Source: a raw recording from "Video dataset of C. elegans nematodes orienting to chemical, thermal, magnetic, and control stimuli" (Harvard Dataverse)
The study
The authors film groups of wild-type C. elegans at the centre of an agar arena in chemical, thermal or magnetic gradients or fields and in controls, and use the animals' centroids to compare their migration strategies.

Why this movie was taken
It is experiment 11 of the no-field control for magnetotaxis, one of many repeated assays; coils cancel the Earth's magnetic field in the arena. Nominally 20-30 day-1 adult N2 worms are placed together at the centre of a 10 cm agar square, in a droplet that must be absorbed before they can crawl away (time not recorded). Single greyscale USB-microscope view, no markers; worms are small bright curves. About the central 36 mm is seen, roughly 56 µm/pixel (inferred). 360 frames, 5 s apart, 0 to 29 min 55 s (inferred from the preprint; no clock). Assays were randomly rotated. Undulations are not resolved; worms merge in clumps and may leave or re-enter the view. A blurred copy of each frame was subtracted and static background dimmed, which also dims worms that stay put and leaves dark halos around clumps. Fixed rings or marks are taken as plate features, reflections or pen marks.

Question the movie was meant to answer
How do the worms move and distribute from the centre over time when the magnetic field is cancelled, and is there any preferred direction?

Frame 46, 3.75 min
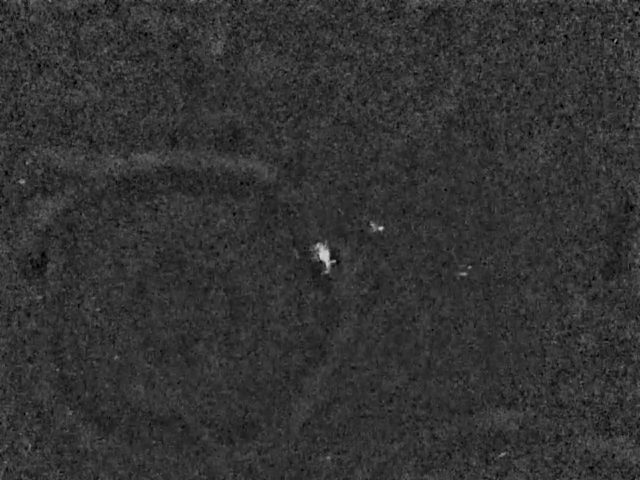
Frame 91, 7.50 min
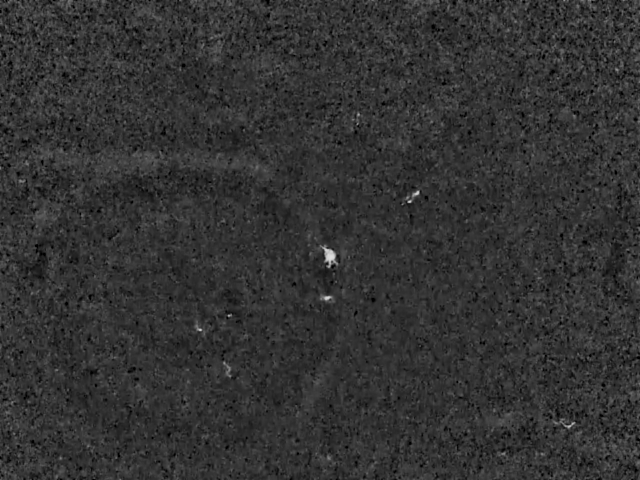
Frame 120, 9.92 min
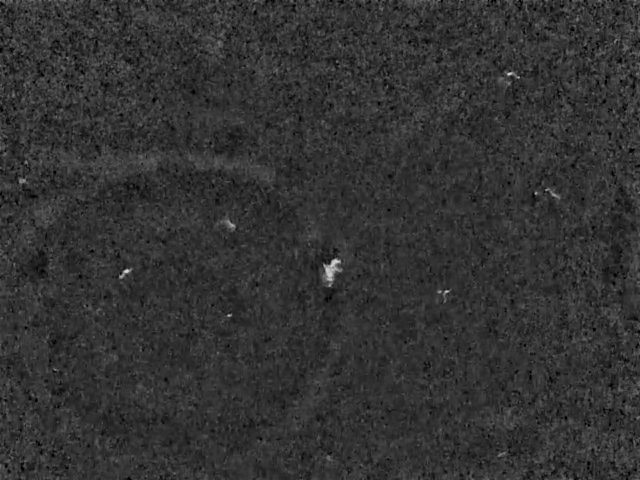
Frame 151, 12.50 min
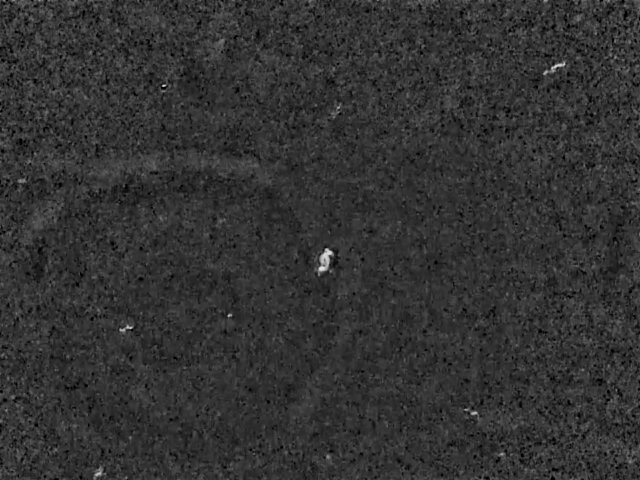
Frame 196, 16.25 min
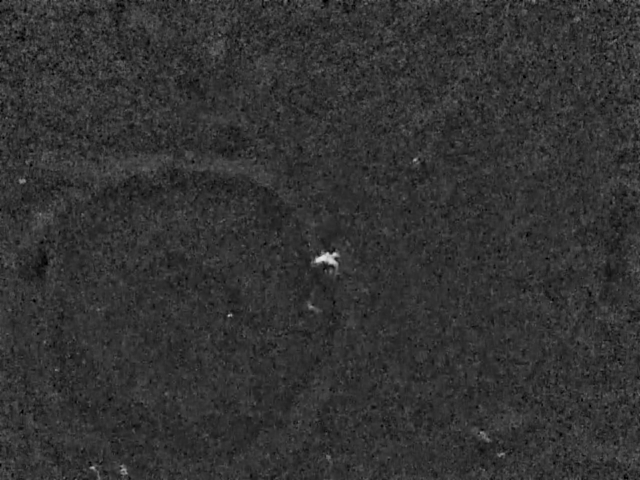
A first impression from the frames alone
Free worms repeatedly return to the release group, some from several millimetres away. Seen in frames: separate animals crawl back and merge with the group near 4.17, 8.42, 16.6, 21.25, 23.75 and 27.59 min. Some of these tracks were followed over 4-7 mm. Established knowledge: worms off food are expected to move from local search to dispersal, and N2 is hypo-social. Inference: at these distances the droplet's capillarity cannot pull worms in. Remaining explanations are residual bacteria, moisture, ascarosides, contact cues, or chance re-encounter with a fairly large target. The return rate has not been compared with a random walk, so attraction is not shown.

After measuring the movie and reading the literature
Crawling worms sometimes wander back to their group
In six control movies, 25 of 89 tracked departures from the release group ended with the worm back at the group, a rate not clearly above what ordinary wandering gives for a sham target, so returns are real but attraction is not shown.

No control here separates the group from its droplet residue, and the tracks were not hand-corrected, so why worms return is inferred, not shown. That they return is seen.

The worms are set down together and a compact group stays at the release point while single animals crawl off. Of six returns named by the first reader, three can be followed by eye to a merge. Two come from more than 4 mm: one worm about 6.6 mm away at frame 90 skirts the group at frame 96 and merges by 101-103, and another leaves around frame 315, goes out to 8.5 mm and rejoins by frame 334. The third had never been beyond 3.8 mm. The others are short-range or cannot be followed. Distances rest on an inferred pixel size.

Tracking found returns in all six movies, 25 of 89 exits past 3.4 mm, though only one in NOFIELD_10.

Is this more than chance? I placed sham targets of the same size behind worms far from the group. Within 4 min an estimated 46% of real exits return, against 35% for sham; the intervals overlap (p=0.063). Real is nevertheless above sham from 2 min on at each radius, p is 0.040 at 3 min for the nearest ring, and six exits lost beside the group may be uncounted returns. Unbiased simulated walks give 33%, but simulated weak steering (42-53%) fits as well. Beyond 5 mm there is no steering toward the group. Ordinary local search and a fairly large target suffice; they are not proved to be all.

One measurement goes against a pure chance reading. Between 2.8 and 5 mm worms turn back toward the group more than sham worms (bias 0.142 against 0.006). It is individually clear in two of six movies, absent in the main one, not clear at 65-100 px, and includes zero without those two movies. Nineteen of 32 strong turn-backs are from crowded NOFIELD_2; twelve inspected included both plain reversals and tracking errors. A strict isolation filter abolishes it but also discards worms reaching the group.

Processing could contribute: frames are 5 s apart, worms merge and fade, and median subtraction dims still worms, so identities can be exchanged near the group. It cannot explain the animals followed by eye.

The record does not report returns; the preprint was not available. The nearest opened paper, PMC6522220, describes cluster-edge reversals and body-length taxis in npr-1 worms on food. Off-food local wandering is established (PMC3818405). What is left as new is small.

Conclusion: returns confirmed, attraction not shown, chance re-encounter best supported (about 0.65).

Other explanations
1. Genuine short-range turning back toward the group or its residue, within about 5 mm. About 0.15.
For: the 50-90 px bias; positive leaving out any one movie (0.116 to 0.163); kept with other free worms at least 25-35 px away (0.142, 0.162). Of 12 sampled of 32 strong turn-backs, several look real (e.g. NOFIELD_7 168-174 and 220-226, CURRENTCTRL_10 193-199).
Against: per movie, the bias interval excludes 0 in 2 of 6 (NOFIELD_2 0.183, CURRENTCTRL_10 0.291). Without those two, chosen after looking, 0.082 [-0.027 to 0.183]. Main 0.029 [-0.164 to 0.282]. At 65-100 px 0.052 [-0.031 to 0.137]. 19 of 32 strong turn-backs are from NOFIELD_2, where a swap (239-242) and a small fixed-looking spot (336-342) were seen. Strict isolation gives -0.011 [-0.119 to 0.095], but that filter also discards worms reaching the group. Sham tracks themselves give positive steer (0.037 [0.006-0.081] at 50-90 px; 0.062 [0.012-0.111] at 90-150 px), so looping paths alone produce some apparent steering.

2. Identity swaps and merging fragments make most of the near-field excess. About 0.3 for the excess; not for the 3 returns followed by eye.

3. More reorientation soon after leaving, without sensing the group. Large turns 0.50 [0.43-0.58] vs 0.34 [0.27-0.40]. It can raise returns; about 0.4 as a contributor, overlapping the main account. Not tested by time since exit.

4. Attraction over more than 5 mm. About 0.03. A gain of 0.4 would give 73% return by 4 min; gains of 0.1-0.2 (42-53%) fit the return rate as well.

5. Droplet capillarity as the cause of returns from more than 4 mm. About 0.01 (inference from scale); holding worms after contact is untested.

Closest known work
Nearest opened: PMC6522220 (passages). Cluster-edge reversals, density-dependent speed and taxis to neighbours (cut-off one worm length) explain npr-1 aggregation on food; N2 disperses after transient aggregation, with weaker density dependence. Same: turning back at a cluster. Differs: on food, mainly npr-1, range about one body length. Left as new: only return counts for N2 on an agar assay plate, and an unproven 3-5 mm bias.

PMC3818405 (passages): off-food N2 paths are locally convoluted with about 1 min orientation memory, yet many are directional for tens of minutes and deviate from a correlated random walk. Same: kind of path and null model. Differs: individuals, no group target. It also warns that a simple random walk is not an exact null.

PMC8260229 (passages): early food-patch leavers attracted to their pheromones, late leavers repelled; MY1, not tested in N2.

PMC4358340, PMC12310198 (abstracts only): local then global search off food.

PMC4445038, PMC8354456 (abstracts only): starved L1 aggregation.

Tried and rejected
Long-range steering: not found. A simulated gain of 0.4 gives bias 0.244 with sd about 0.06 at n=103, so strong steering would have been seen; weak steering would not.

Klinokinesis: at 50-90 px large turns 0.50 away vs 0.35 toward (only 23 toward steps); farther out the opposite, 0.31 vs 0.51 and 0.28 vs 0.41.

Strict isolation filter: bias gone, and negative at 100-130 px (-0.127 [-0.250 to -0.009]) and at lag 4 (-0.143 [-0.271 to -0.003]); lag 5 -0.185 [-0.360 to 0.015]. But steer is positive at lag 2 (0.066 [0.013-0.120]) and at 65-80 px (0.130 [0.002-0.254]). The filter removes worms nearing the clump, so these are inconclusive.

Not done: hand correction, LINMTX movies, time-since-exit matching, and any test separating the group from its wet patch.

